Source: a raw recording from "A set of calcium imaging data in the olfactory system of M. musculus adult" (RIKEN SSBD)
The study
In vivo two-photon GCaMP imaging of the adult mouse olfactory system (sensory neurons, their axon terminals in glomeruli, mitral/tufted cells), comparing activity during nasal airflow (natural breathing, artificial sniffing or continuous flow) and during odors at several dilutions.

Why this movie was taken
It is one trial of many, not chosen for what it shows, in a series with continuous or periodic airflow. Here airflow is continuous, replacing sniff pulses (inferred from label 'Con'); the odor is 'Hex' (hexanoic acid or hexanal) 1:100, inferred from the file label, and may itself be pulsed. The signal is from olfactory bulb mitral/tufted cells (dendrites in glomeruli, inferred); GCaMP variant not recorded. Both panels show the same 509 x 24 µm strip, 0.66 µm per displayed pixel. Top: fluorescence in gray, lightly smoothed. Bottom: dF/F against the mean of 47-52 s, blurred 4 µm: black no change, red +30%, yellow +80%, white +150% or more, blue -25%, cyan -50%. 207 frames, 0.106 s apart, each the mean of 3 scans, cover 47.0-68.8 s of a 76 s recording. Stimulus times are not recorded; odor onset near 54 s is inferred from other sampled trials of the series. Detector offset is not subtracted and motion and bleaching are not corrected, so drift or movement can appear as color.

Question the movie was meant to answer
Does mitral/tufted fluorescence change around the inferred odor time under continuous airflow, and if so where, when and in which direction?

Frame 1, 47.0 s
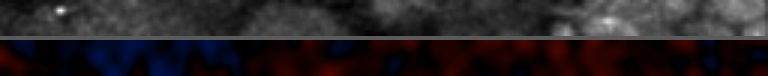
Mitral and tufted cells, the output neurons of the olfactory bulb, carry the GCaMP here, so fluorescence follows their calcium. Each sends a dendritic tuft into a glomerulus, where axons of sensory neurons sharing one odorant receptor release glutamate onto it. Periglomerular and short-axon cells inhibit both sides of this synapse, and granule cells inhibit the output neurons deeper down, so an odor can raise or lower their calcium. This thin strip probably crosses several glomeruli: broad, dim, rounded territories would be dendritic neuropil, separated by darker gaps, while the compact brighter profiles clustered at one end, roughly 10-20 µm across, could be tufted cell bodies or juxtaglomerular dendrites.

In other work, sniffing paces this circuit, partly because sensory neurons also respond to airflow pressure. Continuous flow should remove much of that rhythm, so the test is whether the hexyl odorant, expected near 54 s, excites or suppresses particular glomeruli.

For now the cells appear to be at rest. One broad territory sits slightly below its own 47-52 s average and most others slightly above it, with no glomerulus strongly active. Such weak, patchy deviations could be spontaneous activity, residual airflow drive, noise or slight tissue movement; one frame cannot separate them.

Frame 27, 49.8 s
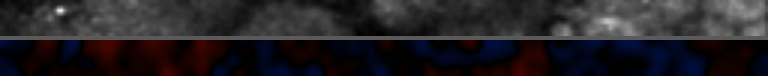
The output neurons remain at rest, but their calcium appears to waver around a steady level. The broad territory at the end away from the bright profiles, below its average at 47.0 s, is above it at 48.4 s, below again by 48.8 s and slightly above now. The small territory near mid-strip is raised at 47.4 s, then low at 48.8 and 49.3 s. These swings are tiny, mostly within about 5% of baseline for a whole territory, reverse within roughly half a second, and none builds.

Pure detector noise should be patchier than this: separate parts of one territory shift together, while parts equally far apart but across a territory border do so much less. That fits tufts of sister cells sharing input and dendritic coupling within one glomerulus, so weak spontaneous activity is plausible. Near 49.3 s most of the strip dips by a few percent together, which could instead be slight tissue movement in depth or a common input. No fixed rhythm is evident. In the sniff-paced trials of this series the same glomeruli pulse every 0.6 s even before odor, so continuous airflow has removed that drive here.

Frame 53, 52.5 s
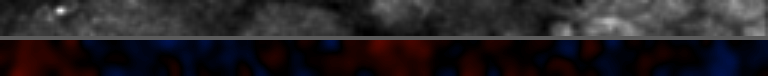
The output neurons still show no odor response, and their calcium keeps wavering within nearly the range already seen. A faint rise runs through the bright profiles and the two broad territories near 51.6 s, only about 3-5%, and has gone 0.1 s later. A brief shared input or a small depth shift bringing those profiles into better focus could do this; so small a change cannot separate them.

The largest excursion so far is more local. Near 52.3 s the small mid-strip territory rises about 12% and the dim territory beside the bright profiles about 9%, while the broad far-end territory dips by 3-4%, and the small territory is already falling back now. Opposite shifts in separate glomeruli favor spontaneous local drive over uniform movement, and fit the idea of sister tufts wavering together within each territory. No glomerulus has begun a sustained rise or fall before the expected odor.

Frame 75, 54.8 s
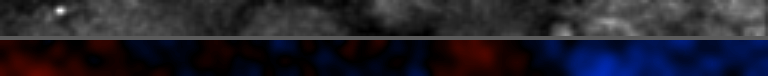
The cells and dendrites in the bright cluster may be starting to lose calcium, the first candidate for an odor effect, though it is small and not secure. Most of the cluster sits about 3-5% below its average near 53.2 s, is back near it at 54.1 s, then falls to about -5% at 54.4 s and -8% at 54.8 s, with patches near -15%. That last dip is slightly deeper than any earlier swing in this trial. The first dip precedes the expected odor, so only the second could fit its onset.

The dim territory beside the cluster is weakly raised for most of this time, but dips by about 3% at 54.1 s just as the cluster recovers. The extreme far end is also mildly raised at the last two moments. If real, the fall would mean that inhibition from periglomerular or granule cells is reducing ongoing firing, since calcium can drop only where there was some activity to lose. A repeat trial of this series dips similarly at about this time but also earlier, at rest, so spontaneous wavering remains as likely. A small depth shift could also dim the cluster. Persistence beyond 55 s would favor suppression. No glomerulus is clearly excited.

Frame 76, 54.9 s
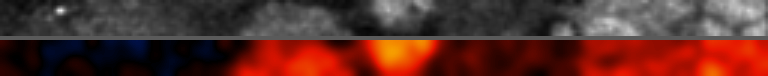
The odor most likely reaches the circuit here: within one 0.1 s step, the output-neuron dendrites of several glomeruli gain calcium together. The small mid-strip territory, near baseline at 54.8 s, jumps to roughly +45%, and almost +60% at its core. The broad territory next to it and the bright cluster reach about +25-30%, several times the earlier flicker. The dim territory between them rises only about 10%, and the far end remains near its average.

Because the rise follows territory borders and skips whole regions, uniform movement in depth explains it poorly, though one frame cannot exclude a jolt. Such a fast, shared onset would fit near-synchronous sensory input driving bursts in sister mitral and tufted cells, with glomeruli differing in receptor sensitivity or inhibition.

The cluster's swing from about -8% to well above baseline rules out the sustained suppression I considered; its dip was brief inhibition, flicker or movement. Whether the rise persists will separate odor drive from a transient.

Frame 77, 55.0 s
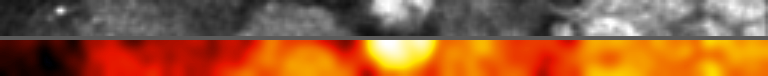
The odor response is growing and recruiting more of the circuit, making a one-frame jolt less likely. Output-neuron dendrites in the small mid-strip territory keep gaining calcium, more than doubling to about +100%, and +130-140% at their core, while its broad neighbor and the bright cluster climb to roughly +55-60%. Two territories that had barely responded now join: the dim one beside the cluster reaches about +50%, and the broad one toward the far end goes from baseline to about +25%. Only the extreme far end stays near rest, so not all the tissue brightens.

I read the skipped regions at 54.9 s as lack of response, but most were about 0.1 s late. Glomeruli whose receptors bind the odorant more weakly would probably reach firing threshold later; early inhibition or lateral excitation through short-axon and external tufted cells could also stagger them. Some of the weaker rise, especially in dark gaps, may be out-of-focus light from active dendrites.

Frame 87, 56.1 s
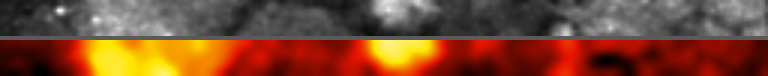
The odor response splits into different time courses, but it is pulsed almost everywhere. Output-neuron dendrites in the bright cluster and the broad territory beside mid-strip peak at about +60-65% near 55.2 s, dip at 55.5 s, rebound to +70-75% near 55.75 s and fall to about +15-20% by 56.1 s. The small mid-strip territory follows the same double peak on a higher floor. The dim territory beside the cluster peaks highest of all relative to its later course, near +107% at 55.25 s, then drops to about +30% by 55.6 s and barely recovers.

The broad territory toward the far end pulses too. It peaks with its neighbors at 55.3 and 55.8 s, each time higher, to about +78%, but falls less between, and at 56.1 s it is already rising again while they are at their trough. The extreme far end gains about 18% at 55.3 s before settling near +9%, a weak response or scattered light.

Two peaks roughly 0.6 s apart suggest paced input: odor pulses, residual breathing or bursting external tufted cells. Feedback inhibition or fast sensory adaptation probably cuts the dim territory's response short; in other work successive inhalations of odorant can facilitate or adapt the glutamate input to different glomeruli (PMC8059884). Such local divergence argues against uniform movement. The late dim territory's strong peak weakens my link between delay and weak receptor binding.

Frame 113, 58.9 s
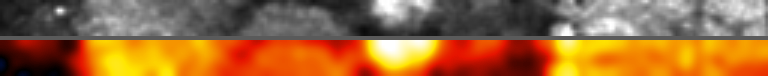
The odor response has become a clocked cycle. Output-neuron dendrites in the bright cluster and the broad territory beside mid-strip fire five more bursts, peaking near 56.4, 57.0, 57.6, 58.2 and 58.8 s and falling to about +10-20% between them. The small mid-strip territory swings with them on a higher floor, never emptying. The spacing is steady at 0.60 s, and no such rhythm existed before the odor. In a repeat trial the bursts keep the same period and the same timing from odor onset, and 0.6 s is the artificial-sniff period used elsewhere in this series. Pulsed odor delivery is therefore far likelier than free-running breathing, local feedback or network bursting.

The glomeruli change differently across pulses. Peaks sink in the broad territory, from about +65% to +50%, and in the dim one, from +35% to +22%. The compact profile at the cluster's edge instead builds, to about +80%. Its bursts stay in step with the cluster, so it shares that timing but facilitates.

The broad territory toward the far end is also paced, swinging between about +70 and +100%. It was in step with its neighbors during the first two bursts; now it crests just after their troughs and sags just after their peaks. Late excitation, or inhibition during their burst, could cause this. The extreme far end stays about 5-10% above baseline.

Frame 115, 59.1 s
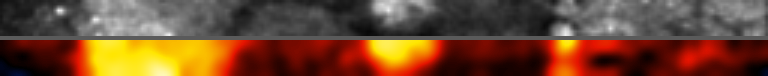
The output neurons in the rhythmically responding glomeruli probably all stop firing together. In about 0.2 s, the bright cluster loses most of its calcium signal, from roughly +60% to +13%, nearly baseline in places. The broad territory beside mid-strip falls from about +46% to +11%, and the dim one from about +22% to +8%. The small mid-strip territory drops only from about +135% to +85% at its core. The decline runs through both steps, fast for many GCaMPs, so input probably ended abruptly between odor pulses, perhaps helped by inhibition.

The broad far-end territory instead sags slightly and then gains, from about +65% to +80%. Slow calcium clearance cannot explain a rise, so its dendrites must still be driven, either late in each cycle or released from inhibition, unless movement lifts its signal. The compact profile at the cluster's edge falls in step with the cluster, from about +80% to +50%, keeping a higher floor. It probably shares the cluster's pulsed input but clears more slowly or receives more background drive.

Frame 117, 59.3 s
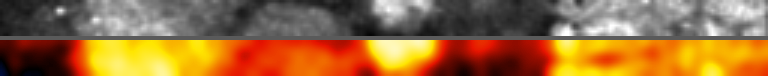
The output neurons start another burst only about 0.2 s after the last one collapsed, so the pause at 59.1 s was a trough in the cycle, not the end of the odor response. The bright cluster leads, climbing from about +13% to +28% at 59.2 s and +60% now. The broad territory beside mid-strip stays near +15% for that first step, then jumps to about +43%. The small mid-strip territory is still draining at 59.2 s, to about +70% at its core, before jumping to +120%. Such small lags, under 0.1 s, fit glomeruli crossing threshold at slightly different times after one shared odor pulse.

The trough falls 0.6 s after the previous one, so the circuit keeps to its clock, and the same tissue wavered far less before the odor.

The dim territory barely rejoins, at about +16%, probably through inhibition or adapted input. The broad far-end territory crests near +92% at 59.2 s, just as its neighbors begin to rise, then starts down to about +86% as they surge. That repeats its shifted phase and argues against steady drive.

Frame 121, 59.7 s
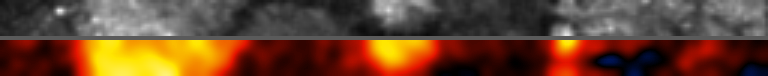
The odor-driven output neurons finish another cycle, while the glomerulus toward the far end again runs out of step. The bright cluster peaks near +67% at 59.4 s, 0.6 s after its last high, then falls almost to baseline by 59.7 s, with patches slightly below it. The broad territory beside mid-strip follows, from about +48% to +9%, while the small one peaks near 59.4 s and still holds about +73% at its core.

The far-end territory does the reverse, sagging to about +60% at 59.5 s and recovering to +76% as the others collapse. Its input is probably paced by the same odor pulses but arrives late, or its own firing is suppressed while its neighbors burst. Mitral cells firing later than tufted cells are a weaker explanation, because their response latencies to odor overlapped broadly in other imaging (PMC6597857). Tilting tissue movement could also produce opposite changes, although structures hardly shift sideways. The compact profile at the cluster's edge falls with its neighbors, from about +80% to +40%, so it differs in its higher floor rather than in its timing.

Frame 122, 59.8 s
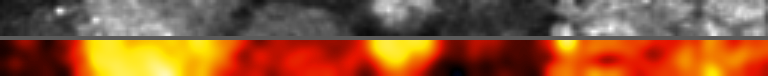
The output neurons fire the next burst of the odor response, and much of the circuit ignites within a single 0.1 s step. The bright cluster jumps from near baseline to about +43% along its whole length, whereas its previous fall took about 0.3 s. This asymmetry fits near-synchronous firing, with slower calcium clearance and GCaMP decay afterward. Its structures brighten largely in place, so sideways movement is an unlikely cause.

The broad territory beside mid-strip rises in the same step, from about +9% to +27%, so its one-step lag at 59.3 s is not fixed. The troughs that precede these bursts, near 59.1 and 59.7 s, are 0.6 s apart, about 1.7 Hz, holding the pulse timing seen since the odor arrived.

Not every glomerulus follows strongly. The dim territory reaches only about +10%, so adaptation or inhibition probably still holds it. The small mid-strip territory rises modestly, from about +73% to +89% at its core, and the far-end one climbs to about +85%, near its crest; a sag in the next few tenths would support its phase offset.

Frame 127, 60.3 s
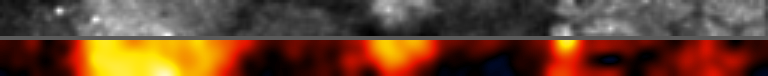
The odor-driven output neurons complete another burst, and the far-end glomerulus sags as predicted, so its phase offset has now repeated. The bright cluster peaks near +65% just before 60.0 s, 0.6 s after its last peak, then falls to about +12% by 60.3 s; the broad territory beside mid-strip peaks near +45% with it. The small mid-strip territory peaks at 60.0 s, around +135% at its core, then falls to about +65%. Successive peaks have sunk gently, in the broad territory from about +70% at the second burst, so the response is adapting slowly.

The far-end territory dips to about +53% at 60.1 s and recovers to +78%, consistent with late input or inhibition during its neighbors' burst. The sag is about a sixth of its actual brightness, several times its few-percent wavering before the odor. A small bright spot at its edge swings with it, but that spot brightened only with the odor, so it is probably an active dendrite or cell rather than a focus marker. The isolated bright point beyond the edge hardly changes, which makes depth movement a weak explanation. The dim territory warms only to about +20%, still largely disengaged.

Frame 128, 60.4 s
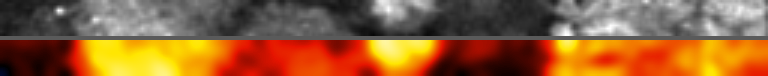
The output neurons fire another odor-driven burst, again within one 0.1 s step, so the circuit is still being paced. The bright cluster climbs from about +12% to +53%, and even its most silent patch, which had dipped to or slightly below baseline, reaches about +30%. The broad territory beside mid-strip rises with it, from about +6% to +33%, and the small mid-strip one from about +65% to +100% at its core. That joint start, across separated glomeruli, fits a shared input better than separate local oscillators. Onsets follow troughs at about 59.1, 59.7 and 60.3 s, so the cycle stays at 0.6 s, as expected of clocked odor pulses.

The slow adaptation of the small mid-strip territory cannot be judged from this step, because its peak is not yet visible. The far-end territory stays near +80%; its earlier sags came 0.2 s or more after the cluster began to rise, so the steadiness here does not yet test the offset. The dim territory remains nearly silent, as though inhibited or adapted.

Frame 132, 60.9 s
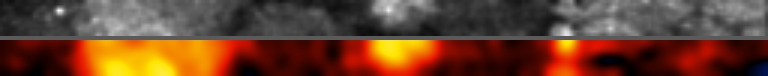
The odor-driven output neurons complete another burst, and the far-end glomerulus sags against it once more, as it has in every recent cycle. The bright cluster peaks near +63% at 60.55 s, is still near +57% at 60.65 s, then collapses to about +10% by 60.9 s; the broad territory beside mid-strip does the same from a lower peak, near +43%. The short crest before the fall suggests that firing continues for one or two tenths of a second, then stops abruptly.

The far-end territory falls to about +48% at 60.7 s, its deepest sag since the first burst, and recovers to roughly +65% as the others empty. Late input or inhibition during its neighbors' burst remains plausible. The isolated bright point beside it hardly changes, which argues against large defocus but not a small depth shift.

The small mid-strip territory peaks near +130% at its core and falls toward +77%. Its peaks have slipped only slightly from cycle to cycle, so adaptation is real but mild there, stronger in the broad territory. The dim territory rises only to about +20%. The compact edge profile again peaks near +80% with the cluster and keeps a floor of about +45%.

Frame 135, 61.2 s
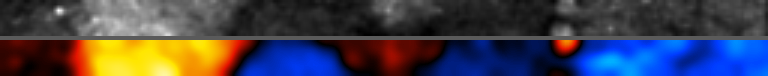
The rhythm of the odor response breaks here: the output neurons miss the burst due just after 60.9 s, ending a run of ten, and many fall below their pre-odor calcium level. Over three successive steps the bright cluster drops from about +10% to -27%, the broad territory beside mid-strip to about -18%, and the dim one to about -9%. They must have had tonic calcium to lose, so inhibition from periglomerular or granule cells, or loss of background sensory drive, is probably silencing ongoing firing. In other imaging, suppression of these cells often came with reduced glutamate input (PMC8059884). The odor may have ended, but a longer pause is possible.

The small mid-strip territory drains from about +57% to +11%, so its high floor between bursts depended on repeated drive, not just slow clearance. The far-end glomerulus instead crests on schedule, near +86% at 61.1 s, about 0.5 s after the last burst although no new one has begun, and is already turning down. Its crest therefore probably belongs to the preceding pulse, a late response or a release from inhibition, rather than anticipating the next. The cluster's structures dim in place, so movement alone is unlikely, though tilt could contribute.

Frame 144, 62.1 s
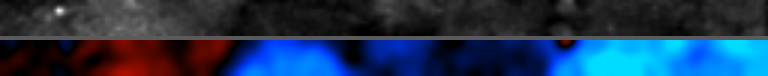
The odor drive has almost certainly ended: the output neurons fire no burst for more than one full cycle, and even the far-end glomerulus empties. Its dendrites fall smoothly from about +78% to +10%, halving in roughly 0.4 s, while the isolated bright point beside them stays sharp and in place, so defocus is unlikely. Such a slow decline, whether from lingering sensory input or calcium clearance, would also soften a 0.6 s rhythm, helping explain its shallow swings during the odor. Yet its sag before 60.7 s was steeper than this final decay, so either inhibition pulled calcium down in those sags or lingering input slows the emptying now.

The suppression elsewhere persists and deepens, to about -43% in the bright cluster, with patches at -50% or below, and about -30% in the broad territory beside mid-strip. The small mid-strip territory also goes below baseline, by about 12%. The compact edge profile joins them at about -26%, with only its upper part still close to baseline. The dim territory is already recovering. Loss of tonic drive from adapted sensory neurons, or lasting granule or periglomerular inhibition, could explain this rebound silence.

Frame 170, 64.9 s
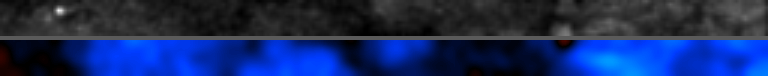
The output neurons are now in a lasting post-odor depression that glomeruli enter and leave at different times. The far-end glomerulus is the latecomer: its dendrites drop from about +10% to slightly below baseline by 62.6 s, then sink to about -20% by 63.5 s and -23% after 64 s. Its response therefore also ends in rebound silence, crossing baseline about 1.5 s after the cluster did. Meanwhile the bright cluster recovers slowly, from about -43% to -26%, and the broad territory beside mid-strip from roughly -30% to -23%. The dim territory is already near baseline by 62.6 s.

This staggering argues against one bulb-wide inhibitory event and favors glomerulus-specific causes, probably adapted sensory neurons, lingering local inhibition or intrinsic afterhyperpolarization. The cluster's recovery and the dim territory's stability make general bleaching unlikely, and a repeat trial of this series shows the same order and depths. The small mid-strip territory, the strongest responder, falls only to about -13%, so depression does not simply scale with excitation; lost tonic firing may matter more, though unsubtracted offset understates drops in dim tissue.

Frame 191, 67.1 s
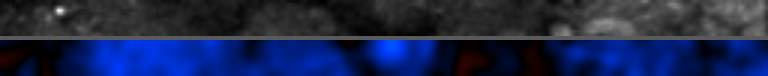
The output neurons are climbing out of the post-odor depression, each glomerulus at its own pace and without a new burst. The bright cluster recovers most, from about -30% to roughly -10 to -15%, with parts back at baseline; its structures regain brightness in place. The broad territory beside mid-strip eases from about -25% to -15%. The far-end glomerulus, the last to fall, has barely lifted, to perhaps -20%. The dim territory only flickers around baseline.

Such a gradual return over seconds suggests tonic firing resuming as sensory neurons recover from adaptation or local inhibition wanes; an afterhyperpolarization alone would usually be shorter. The small mid-strip territory complicates this: it went silent well before the far end, yet stays near -20 to -25%, so recovery does not simply follow the order of silencing. Slow drift or local bleaching could hold these two down, although the far end's isolated point stays bright and sharp.

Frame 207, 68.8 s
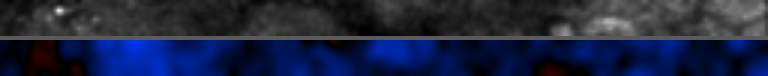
The output neurons keep easing back toward their pre-odor calcium level, with no new burst, and recovery now slows as little is left to regain. The bright cluster wavers between about -15% and -5%, ending near the top of that range, and the broad territory beside mid-strip lifts to roughly -7%. The small mid-strip territory finally follows slightly, from about -16% to -12%, which weakens local bleaching as the reason it stayed low. The far-end glomerulus, last to be silenced, has lifted only to about -15%; lingering inhibition, adapted sensory input or slow drift could each hold it there. The dim territory only flickers around baseline.

So in this trial, under continuous airflow, calcium rises near 54.9 s in most glomeruli and comes in ten bursts 0.6 s apart, with smaller, phase-shifted swings on a high floor at the far end. After about 61 s it falls below baseline for seconds. The rhythm is absent before and after the odor and keeps the same timing from odor onset in a repeat trial, so pulsed odor delivery is its likely source, although no stimulus record confirms it.

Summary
Mitral and tufted cells extend dendritic tufts into glomeruli, where sensory axons excite them and local interneurons inhibit them; their GCaMP signal follows calcium. From 47 to 54.8 s these output neurons only flickered, mostly within 5% of baseline and at most about 12% for a whole territory. Between 54.8 and 54.9 s several glomeruli gained calcium together, and by 55.0 s all but the extreme far end had joined, the small mid-strip territory exceeding +100%. Ten bursts then followed at a steady 0.6 s. The bright cluster and the broad territory beside mid-strip rose and fell almost fully; the small territory pulsed on a high floor; the dim one spiked once above +100%, then pulsed weakly. The far-end glomerulus burst in step at first, then shifted phase, swinging between about +50 and +100%. After 60.9 s no further burst came. Calcium fell below baseline, to about -43% in the cluster, while the far-end glomerulus emptied about 1.5 s later. Most territories had partly recovered by 68.8 s. Pulsed sensory drive, shaped by adaptation and local inhibition, probably explains this sequence.

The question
Yes, for this trial. Under continuous airflow, mitral/tufted fluorescence clearly rises at 54.9 s, close to the inferred odor time, across most of the strip. The rise continues in 0.6 s bursts until about 61 s. A decrease follows, deepest in the bright cluster near 62 s and still visible at 68.8 s. A repeat trial reproduces the onset, bursts, shifted far-end phase and later decrease. In sniff-paced trials the same glomeruli pulse every 0.6 s even before odor, the cluster by about 17% either way; here any such rhythm is about 1%. The abrupt, territory-specific rise far exceeds the earlier flicker, so movement or bleaching is an unlikely main cause. Attribution to odor remains inferred, because stimulus times are unrecorded and no odor-free trial was examined. Late small decreases could include drift.

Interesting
1. Bursts 0.6 s apart appear only during the response and share onsets across separated glomeruli. They keep the same timing from odor onset in a repeat trial, so pulsed odor delivery is much likelier than breathing or network bursting. The rhythm is secure; its source is inferred. Record respiration and odor valve timing, then change the pulse rate.

2. The far-end glomerulus joins the first two bursts in step, then crests after the others' troughs and sags after their peaks. A final crest at 61.1 s comes about 0.5 s after the last burst, with no new burst, which suggests a late response or release from inhibition. The phase shift is convincing and repeats; the cause is open. Image its sensory axons, and block GABA receptors locally.

3. Glomeruli change differently over identical pulses: the dim one collapses after the first, the broad one declines by about a third, and the compact profile at the cluster's edge grows. Successive inhalations of odorant can likewise facilitate or adapt glutamate input (PMC8059884). Compare sensory terminals with output neurons.

4. Calcium falls below baseline for seconds after the response, and depth does not follow response size. Lost tonic drive or lingering inhibition could cause it. Confidence is high for the bright cluster and good elsewhere, since the repeat agrees. Correct offset and motion, and vary airflow.

